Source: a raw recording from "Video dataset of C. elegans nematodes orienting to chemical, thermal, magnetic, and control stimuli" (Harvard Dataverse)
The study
The authors film groups of wild-type C. elegans in chemical, thermal, magnetic or control conditions and track animal centroids to compare behavioural strategies during migration.

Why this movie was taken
It is one of several repeats of the chemical assay, not chosen for what it shows. Nominally 20-30 day-1 adult N2 worms are placed together in a droplet at the centre of a 10 cm square of agar; they can crawl away only once it is absorbed, at an unrecorded time. Diacetyl (0.1%), used as attractant, was painted along one plate edge, out of view, 25 min before the assay. The gradient's direction in the image is unknown. This is a single low-magnification greyscale view without fluorescent markers; worms are small bright curves. Only the central ~36 mm is seen (about 56 µm/pixel, inferred). There are 360 frames, 5 s apart, about 30 min (inferred; no printed clock). Undulations are not resolved, clumped worms merge, and worms may leave or re-enter. Background subtraction dims long-stationary worms and leaves dark halos around clumps. Fixed grid lines and dark marks are taken as plate features, reflections or pen marks of unknown meaning.

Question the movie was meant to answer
How do the worms move and distribute over time after release in a linear diacetyl gradient, and is there any directional bias?

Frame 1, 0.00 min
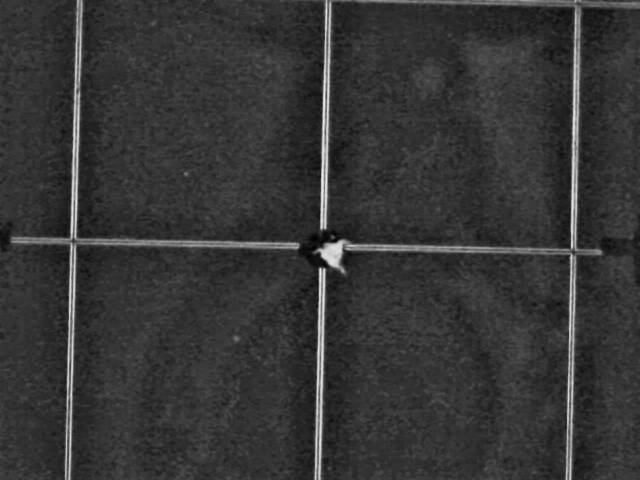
The animals are day-1 adult C. elegans, each about a millimetre long, which crawl on agar by passing dorsoventral bends along the body. From other work, the paired AWA neurons in the head detect diacetyl through the receptor ODR-10, and downstream interneurons turn changes in concentration over time into behaviour. Worms moving up a gradient suppress reversals and sharp turns, worms moving down it make more of them, and they also curve gradually toward the attractant. The assay asks whether these individual decisions add up to a directional drift of the group, against the spread expected from undirected exploration. Diacetyl is volatile and has had at least 25 minutes to spread, so a gradient probably already exists, though its direction here is unknown.

At this moment the worms have not dispersed. Essentially all of them are packed into one merged mass about 2 mm across at the release point, and no clear worm lies on the surrounding agar. Capillary forces in the remaining liquid probably hold them together, since thrashing worms cannot easily break a droplet's surface. The tapered projections at the mass's corners are probably body ends reaching outward, but one frame cannot show whether any worm is leaving, and the clump's lopsided shape is not evidence of attraction.

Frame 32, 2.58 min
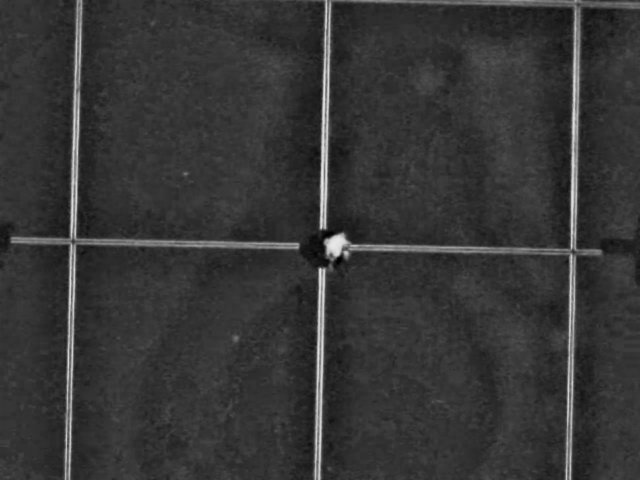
The worms are active but still held at the release point. The clump keeps changing outline, and body ends reach out from its edge and are drawn back: the long projection seen at the start is gone within half a minute, and others appear later at different places along the rim. By now the margin looks looser, with one or two small pieces almost separate, probably parts of individual worms, but none has crossed onto the open agar.

From other work, adults crawl on agar at roughly 0.1-0.2 mm/s, so a free worm could have covered more than a centimetre by now. The group is therefore confined rather than dispersing slowly. Residual liquid still best explains this, since N2 worms, unlike some wild strains, rarely aggregate socially. The mass shifts only a fraction of a millimetre as it reshapes, so any response to diacetyl cannot yet be read as migration.

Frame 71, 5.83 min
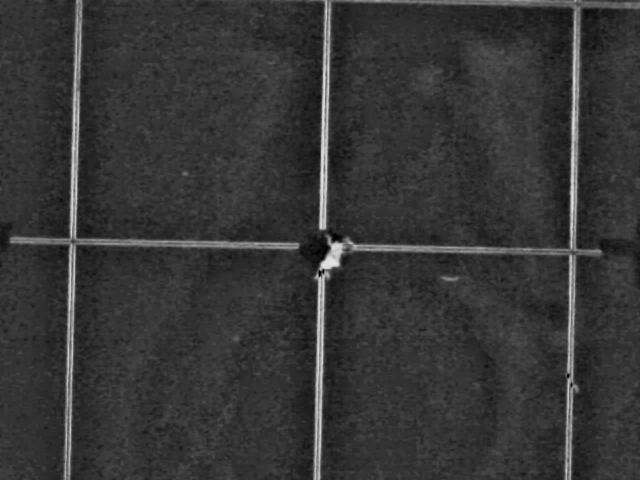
The first worms have escaped, and the clump has begun to shed animals one by one. For over a minute body ends still only probed outward from a looser, more ragged rim. Between about 4.2 and 4.8 min two or possibly three worms broke onto open agar. The leader, if I have followed the same animal, then covered roughly 12 mm in about a minute, near 0.2 mm/s, while another moved at about half that speed. The jump from no net progress to normal crawling speed supports physical confinement rather than inactivity: as liquid drains, surface tension probably weakens at the rim, freeing the outermost worms. More body ends now extend beyond the clump's edge, but most animals remain inside.

The escapees head broadly to the same side. They could be making sustained runs up the diacetyl gradient, with few reversals, but they could equally have left where the film thinned first. So few animals and an unknown gradient direction cannot establish attraction.

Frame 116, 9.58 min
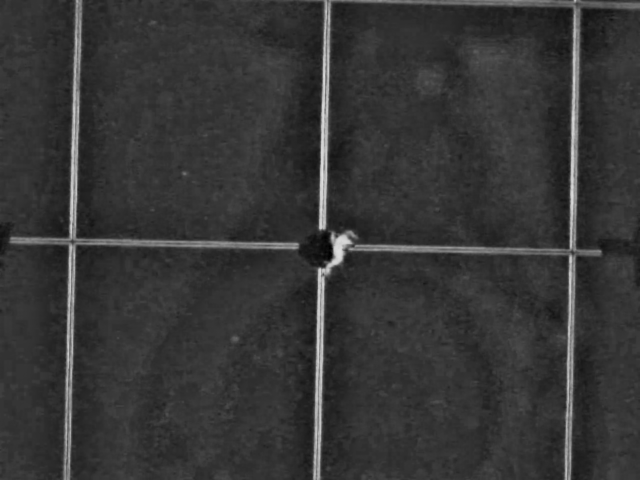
Two more worms come free early in this interval, and then release stalls. The first leader runs out of view at about 6.1 min, while the second escapee, which had hesitated, speeds up to nearly 0.2 mm/s and crosses the grid line. A third worm detaches from another part of the rim at about 6.0 min and runs at roughly 0.25 mm/s. The second and third take quite different paths, yet both fade at the field's edge near 7.1 min, only a few millimetres apart. A fourth leaves at about 6.8 min, curves through a right angle at roughly 0.15 mm/s, almost stops for about 25 s, then runs on and fades near the edge at 9.0 min.

No further worm detaches up to 9.6 min, so shedding is intermittent, and most animals are still probably held by residual liquid. Body ends still extend and withdraw at the rim, and the clump goes from ragged to forked to compact, then to a narrow crescent, so the worms are active. The crescent may follow the edge of shrinking liquid, but its smaller area cannot be read as fewer animals, since overlap and background subtraction both affect it.

All four escapees crossed the same broad side of the plate. Curving onto similar end points fits AWA-driven steering in diacetyl, but four animals leaving from nearby parts of the rim are too few for directional bias.

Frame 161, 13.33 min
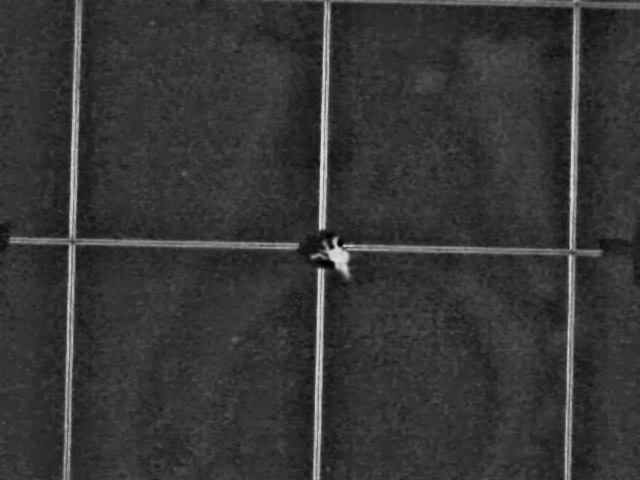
Worms are again leaving one at a time, but leaving does not guarantee dispersal. By 10.2 min one is crawling about 5-6 mm from the clump; the same animal is faint near the field's edge 40 s later, having averaged roughly 0.2 mm/s. That fits a sustained run with few reorientations. A second worm, seen about 2 mm out at 11.5 min, gains almost no ground over the next 35 s as it shortens, bends and extends, so it paused and turned. It then crosses the grid line and crawls back, touching the rim by about 12.4 min and merging with the mass again.

Within the clump, several thin body ends now reach back over the area the worms had vacated. The narrow crescent was therefore temporary, which weakens my shrinking-liquid-edge reading. Escapes still favour one broad side, but the probing inside does not, so a shared exit remains as plausible as attraction to diacetyl.

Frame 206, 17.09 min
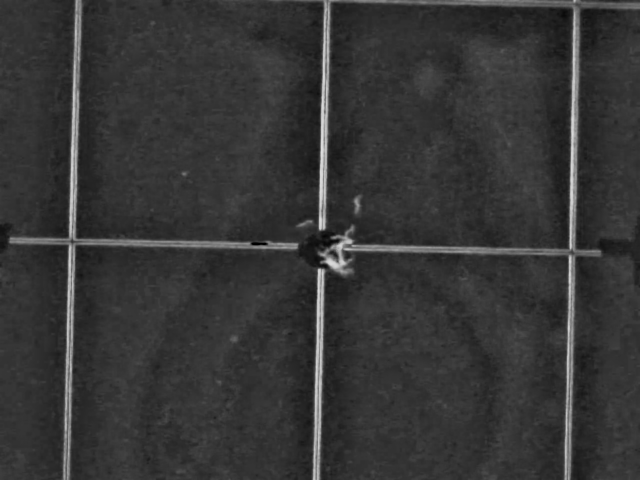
The clump is loosening, and worms are now escaping more often and to more than one side. The first to leave away from the favoured side does so early: a worm crosses the vacated patch at about 13.4 min, and one, probably the same animal, then runs about 4-5 mm out on the opposite side, turns and is back at the rim by 14.6 min. Meanwhile a gap opens inside the mass. By 15.2 min another worm crawls about 4 mm out on the favoured side; it is nearly 7 mm out 40 s later after a turn and a brief stall, then runs on to about 14 mm by 16.5 min. At that time three free worms lie in widely separated directions, and one of them leaves the field at about 16.9 min. Two worms meet on the opposite side; one of them appears to head back round the rim, while the other is probably the dark break crossing the grid line at 17.1 min. A fresh escapee also lies near the clump.

The remaining mass is now a network of separable bodies, consistent with liquid draining and capillary hold weakening around more of the rim. This spread weakens both the shared exit and my earlier one-sided pattern. It looks more like undirected early exploration than a common diacetyl-driven heading, though the turning back on the opposite side leaves room for reorientation up the gradient.

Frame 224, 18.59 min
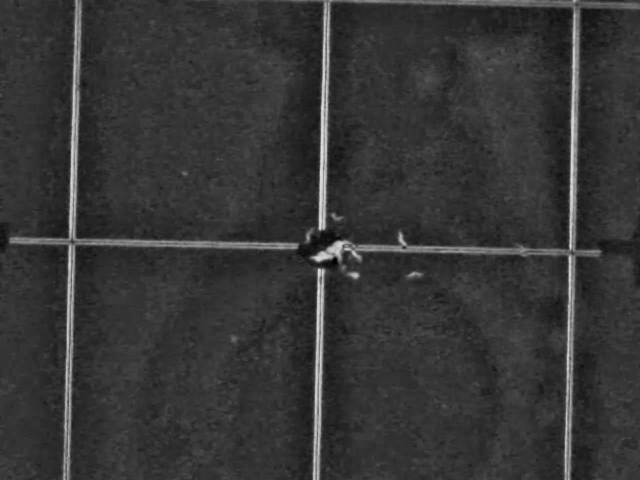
Individual worms are now reorienting after they leave, so an exit heading predicts little about where an animal ends up. One free worm, probably the same animal throughout, ran about 8 mm from the clump, slowed almost to a stop for about 15 s, then swung around in a wide arc at roughly 0.3-0.4 mm/s, and by 18.6 min is probably crossing the horizontal grid line well out on another side. The dark break seen earlier was indeed a worm: it ran on to about 7.5 mm on the opposite side, turned back and apparently rejoined the clump. Another travelled about 3-4 mm and probably returned too.

Meanwhile a two-worm strand appears to have separated at the rim, and another escapee has paused. Most animals clear of the clump now lie on one broad side. Such pauses and turns could reflect AWA-driven reorientation toward diacetyl, but off-food local search also produces them, and the returns argue against a strong common drift so far.

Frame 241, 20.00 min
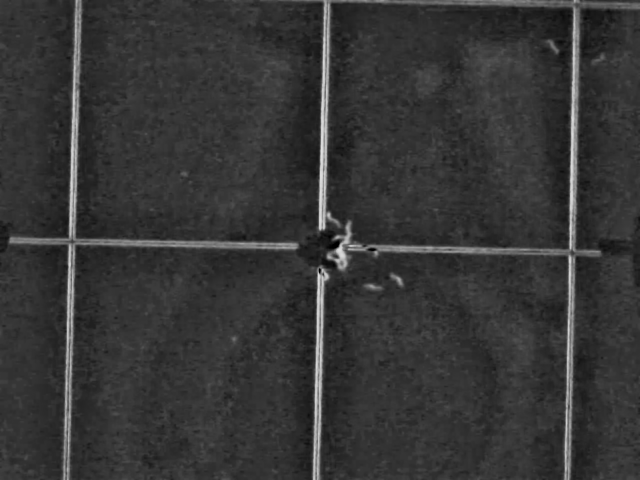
Several escaped worms are now making long runs into the same region of the plate, the strongest hint of a shared heading so far. The worm crossing the grid line at 18.6 min turned away from it and kept a nearly straight course at roughly 0.13 mm/s. A second, probably one of the worms that had been nearer the clump, curved onto a similar course at about 0.2-0.25 mm/s. Both end some 17-19 mm out, only a few millimetres apart. A third fades from view near the field's edge on that side.

This gradual curving followed by sustained running fits AWA-driven steering and suppressed reversals in diacetyl, and it weakens my earlier leaning toward undirected exploration. Yet a common exit side or chance could also align so few animals.

One worm strayed onto the opposite side but rejoined the clump. The remaining bodies have opened into loose loops at the favoured rim, vacating much of the original patch, and two fresh escapees lie a few millimetres beyond. That bias could reflect attraction or where the liquid drains last.

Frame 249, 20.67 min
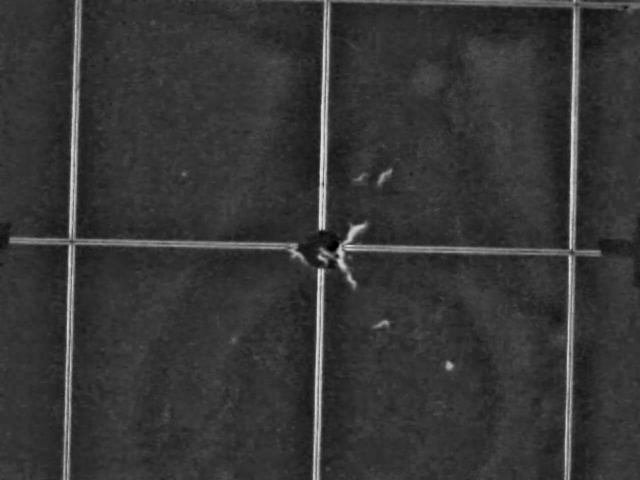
The clump is now breaking into separate streams, and escapees on the same broad side are fanning apart rather than holding one heading. The two worms just beyond the rim at 20.0 min both ran nearly at right angles to the earlier long-distance runners. One continued at about 0.15 mm/s and is now compact, possibly curling into a turn. The other covered about 4 mm, then turned and is heading partly back. Two newer escapees reached about 5 mm out, roughly along the earlier runners' course. One of those runners slowed and wavered before nearing the field's edge; the other is lost from view.

Sharing a side but not a heading could reflect weak AWA-driven bias, as well as local exit conditions, so the hint of a common heading looks weaker.

At least one worm, probably more, has moved around the vacated patch to its opposite rim, where a thin strand now extends. That weakens the idea that liquid persists only on the favoured side.

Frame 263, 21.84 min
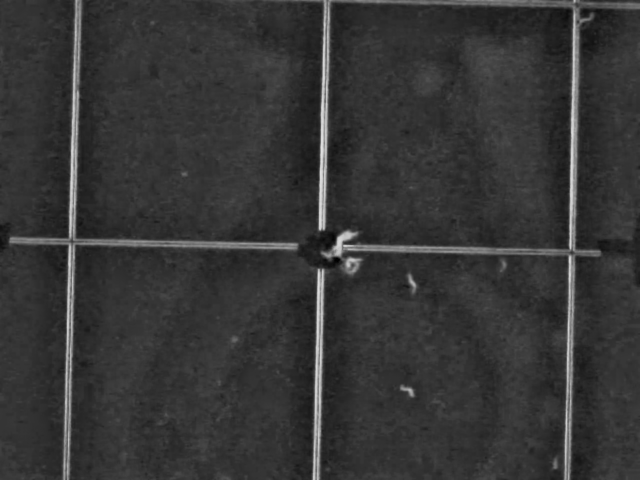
The escaped worms now differ mainly in whether they keep running or steer. Five are clearly free, all on the favoured side, but they do not share a heading. One, from the pair near 5 mm out, ran about 14 mm nearly straight at roughly 0.2 mm/s. Its partner curved steadily at about 0.16 mm/s, crossing the horizontal grid line. Of the two that had turned or stalled, one resumed running outward at about 0.18 mm/s, and the other looped partly back toward the clump, though identities could have swapped when they nearly touched.

The long runs and gradual curving fit AWA-driven reversal suppression and steering, but off-food roaming produces both too.

The worms at the opposite rim briefly extended outward, then withdrew, so my argument from them against lingering liquid on the favoured side was premature. The remaining bodies now cluster at that rim, where a newly detached worm leaves and a ring, too long for one adult, probably holds at least two entangled animals. Shared exit conditions still compete with attraction.

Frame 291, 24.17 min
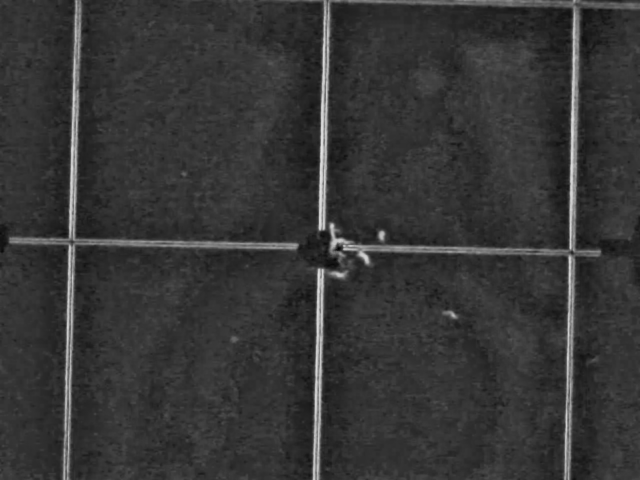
The clump is now feeding a succession of worms into one sector of the plate, where they keep turning as they go. The ring has opened, and a worm next seen about 3 mm out probably came from it; another follows within 45 s. By 23.0 min four are spread through this sector. One ran outward at up to 0.25 mm/s, then idled for some 20 s near the field's edge before resuming. The worm that had been looping back kept approaching the clump to within about 7 mm, curled briefly, then swung outward again; a third stalled and also turned back for a time. The earlier curving worm meanwhile reached the field's edge on the favoured side. From 23.4 min several bend toward a similar heading at roughly 0.1-0.2 mm/s, and most are soon lost near the field's edge, though the last visible there has turned back by 24.2 min.

Turning back and then running outward again is what AWA-driven run-and-turn chemotaxis would produce, and it is harder to explain by a shared exit alone. However, off-food search also contains such turns.

The remaining mass is now a loose tangle. Three worms or short strands lie at or just beyond its rim, one across the grid line, consistent with weakening liquid hold.

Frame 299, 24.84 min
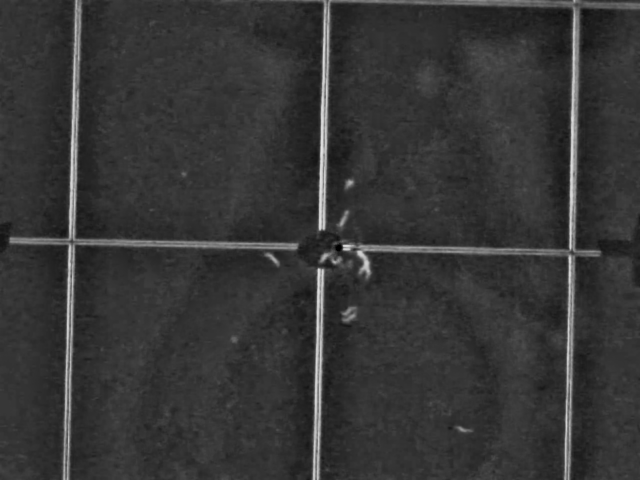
The clump is now breaking up on several sides, so the single-sector stream I described at 24.2 min was temporary. In about 40 s, worms leave in at least three directions. One crosses the vertical grid line and creeps about 3 mm out on the opposite side, at only 0.05-0.1 mm/s; two leave by a third side and end side by side about 4 mm out, probably touching; another slips off the rim on a fourth. Liquid has probably drained around most of the rim. The scattered exits argue against a strong common pull at release, and each heading probably reflects where the animal came free.

Farther out, the worm that had turned back swung through a wide arc to run outward again, at roughly 0.2-0.3 mm/s. A second crossed the grid line, turned, and probably recrossed it to become the outer worm on that fourth side. Both paths are compatible with AWA-driven steering or off-food search. A few entangled bodies remain, including a forked strand at the favoured rim.

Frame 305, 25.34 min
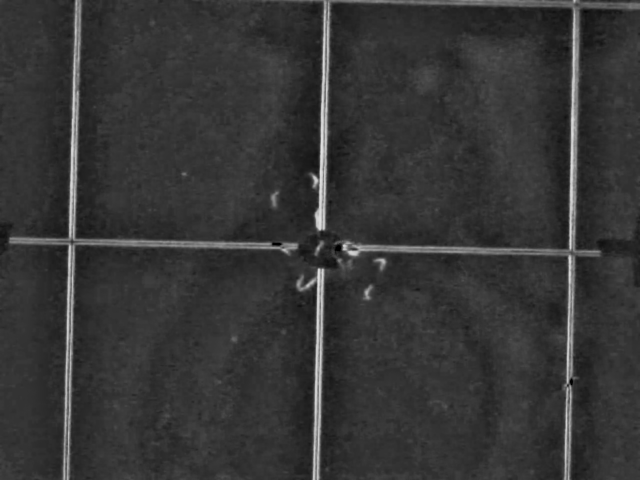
The last knot is coming apart into individuals, and the freed worms are heading in different directions rather than drifting together. The forked strand at the favoured rim resolves into two animals now about 2 mm apart. Other worms emerge on the opposite side and across the vacated patch, so little entanglement remains.

Some departures reverse: the worm that had just slipped off the fourth side apparently rejoins the clump within 10 s. The pair outside the third side separates; one heads back almost to the rim, the other lingers across the grid line and then probably follows. The outer worm on the fourth side stalls and briefly curls, possibly in a sharp reorienting turn, then crosses the vertical line at about 0.2 mm/s. The slow worm on the opposite side turns and runs across the horizontal line at roughly 0.1 mm/s.

Only the farthest worm keeps running outward, curving at about 0.22 mm/s. This mixture suits off-food local search at least as well as AWA-driven attraction.

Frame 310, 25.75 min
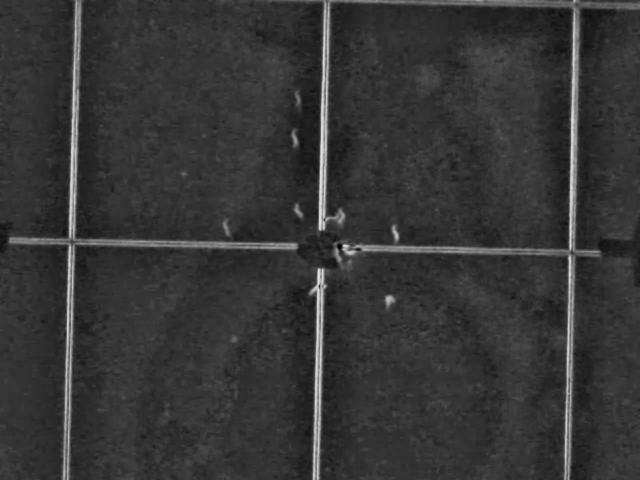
The release point is now almost empty. About nine animals are free, crawling or turning on every side, so the earlier one-sided pattern no longer describes the visible worms. Those already out of view are uncounted.

Two worms beyond the fourth side converge, touch, then run on in tandem at roughly 0.14-0.18 mm/s. Shared AWA-driven steering could align them, but so could contact or chance.

Elsewhere reorientation dominates. On the favoured side, one worm shortens as if curling, then runs across the horizontal line at about 0.2 mm/s, while its neighbour turns back and is now compact. The worm on the opposite side runs out at about 0.2 mm/s, then turns sharply. The farthest worm did not keep running outward as I described; it arced back over the grid line and faded from view.

Two or more escapees meet beside the vertical line, so contact outlasts release, probably through residual liquid or chance encounter. Such varied turning again favours local search over a strong diacetyl pull.

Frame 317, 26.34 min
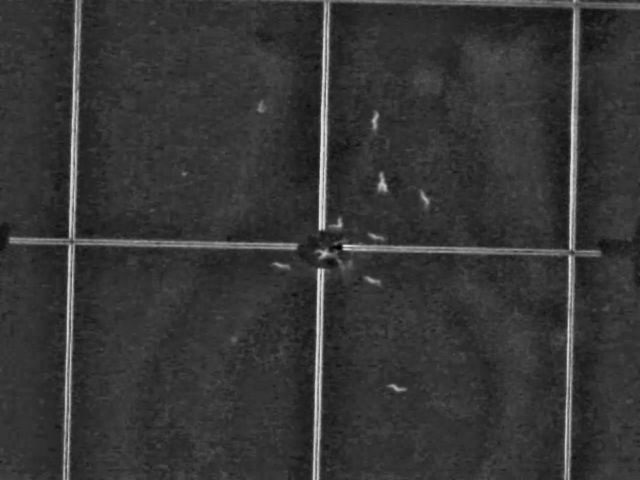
The freed worms are now turning sharply and running again, often back toward where they started. The tandem pair has split: the leader crossed the vertical grid line, turned, and now runs back toward the release point at about 0.25 mm/s, while its partner veered the other way and slowed. Their shared course was therefore brief, which weakens common AWA-driven steering. The worm on the opposite side also turned around and is returning at roughly 0.25-0.3 mm/s.

On the favoured side, the compact worm curled into a ball for several seconds, as in an omega turn, then ran outward at about 0.25 mm/s. Another arcs through a wide loop. Two worms near the vertical line probably travel in contact, at only about 0.08 mm/s.

Calling the release point almost empty was premature: at least two bodies, probably from the rim knot, now cross there.

Most free worms lie between the favoured and fourth sides, but their headings differ. Such returns suit off-food local search better than sustained diacetyl attraction, though a shallow gradient could still bias the turns.

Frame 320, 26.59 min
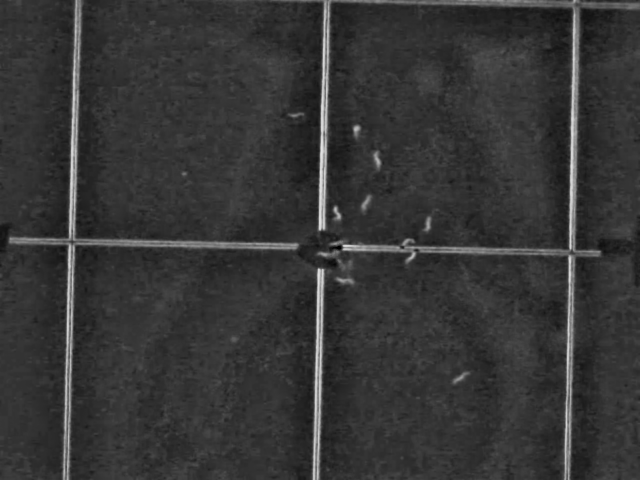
The returning worms are not being drawn back into the clump. The one coming in from the opposite side passed just beside the release point, crossed the vertical line and continued toward the favoured side at about 0.25 mm/s. Once free, it moved past the remaining bodies, which argues that residual liquid or entanglement, rather than social attraction, held the group together.

Contact also proves brief. Two worms that had been touching between the favoured and fourth sides separated within 10 s, one running outward and its partner toward the release point. Farther out, another worm slowed and curled into a compact shape, probably a reorienting turn. Two more are converging at the horizontal line.

About ten worms are free, nearly all now on the favoured half. About half gained ground that way, including the fastest outer runner at about 0.25 mm/s, while others moved away or stalled. AWA-driven steering could contribute, but 15 s of mixed headings does not show it. At least two bodies remain at the release point.

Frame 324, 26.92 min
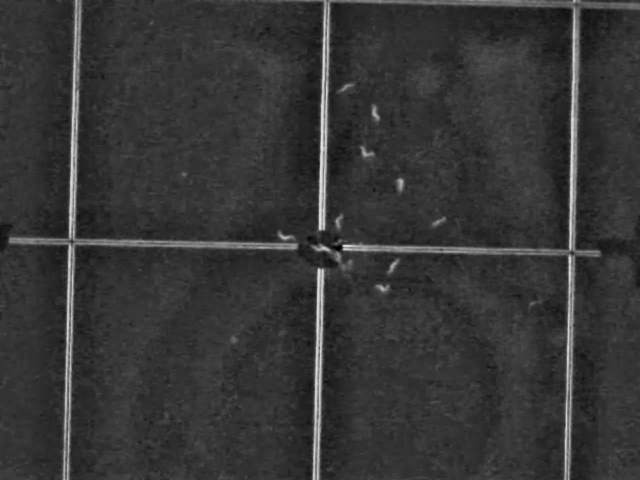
Contact between free worms reshuffles their positions but does not make them a group. At the horizontal line, about three worms touched, then separated within 10 s: one ran toward the fourth side at roughly 0.25 mm/s, one headed farther out on the favoured side, and one crossed to the other side of the line. The last two may have exchanged identities while overlapping.

Reorientation still interrupts runs. The worm that had passed the release point slowed steadily from about 0.2 mm/s to a stop, then bent sharply. Another backtracked and curled before moving off, while two toward the fourth side stalled. Two runs continue. The outermost runner probably kept going at nearly 0.3 mm/s before fading near the field's edge. The former tandem follower, which had strayed onto the opposite side, has turned round and crossed back over the vertical line onto the favoured half at roughly 0.15 mm/s.

Two worms reached the release-point rim; one stays there, while another body emerges on the opposite side, probably having crossed the patch. My claim that returning worms are not drawn back therefore applied too broadly. Occupancy still favours one half, but headings do not, so local search explains this at least as well as AWA-driven bias.

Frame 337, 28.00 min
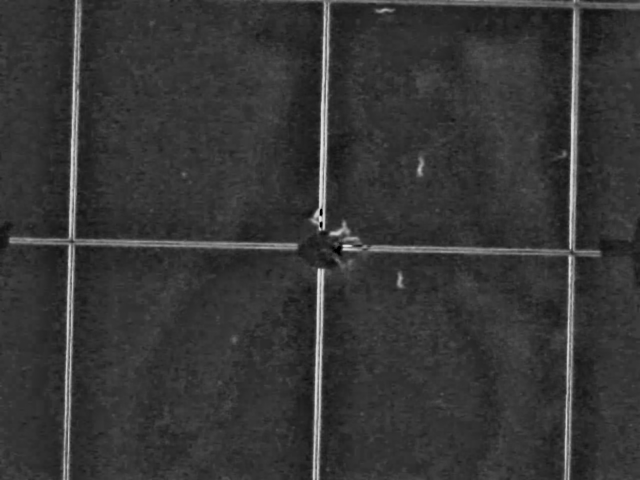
The release point is regaining worms, so dispersal is no longer a one-way loss from the clump. Of roughly ten animals free a minute ago, about four remain clearly free in view. Some left the field, but at least three appear to have crawled back: one from the opposite side, one from the third side, and one or two from between the favoured and fourth sides. Several bodies now touch or cross along the rim while the central patch stays mostly clear, so my description of the last knot coming apart was premature.

Off-food local search would bring worms back, and contact or a moist rim could then hold them. Carried-over bacteria or worm-derived odours might also contribute.

Other animals keep running: one crossed the horizontal line toward the fourth side at about 0.15 mm/s, and probably another reached the far vertical line at about 0.2 mm/s. A newly released worm heads to the third side. AWA-driven steering remains possible for the long runs, but simultaneous returns argue against a strong shared diacetyl response.

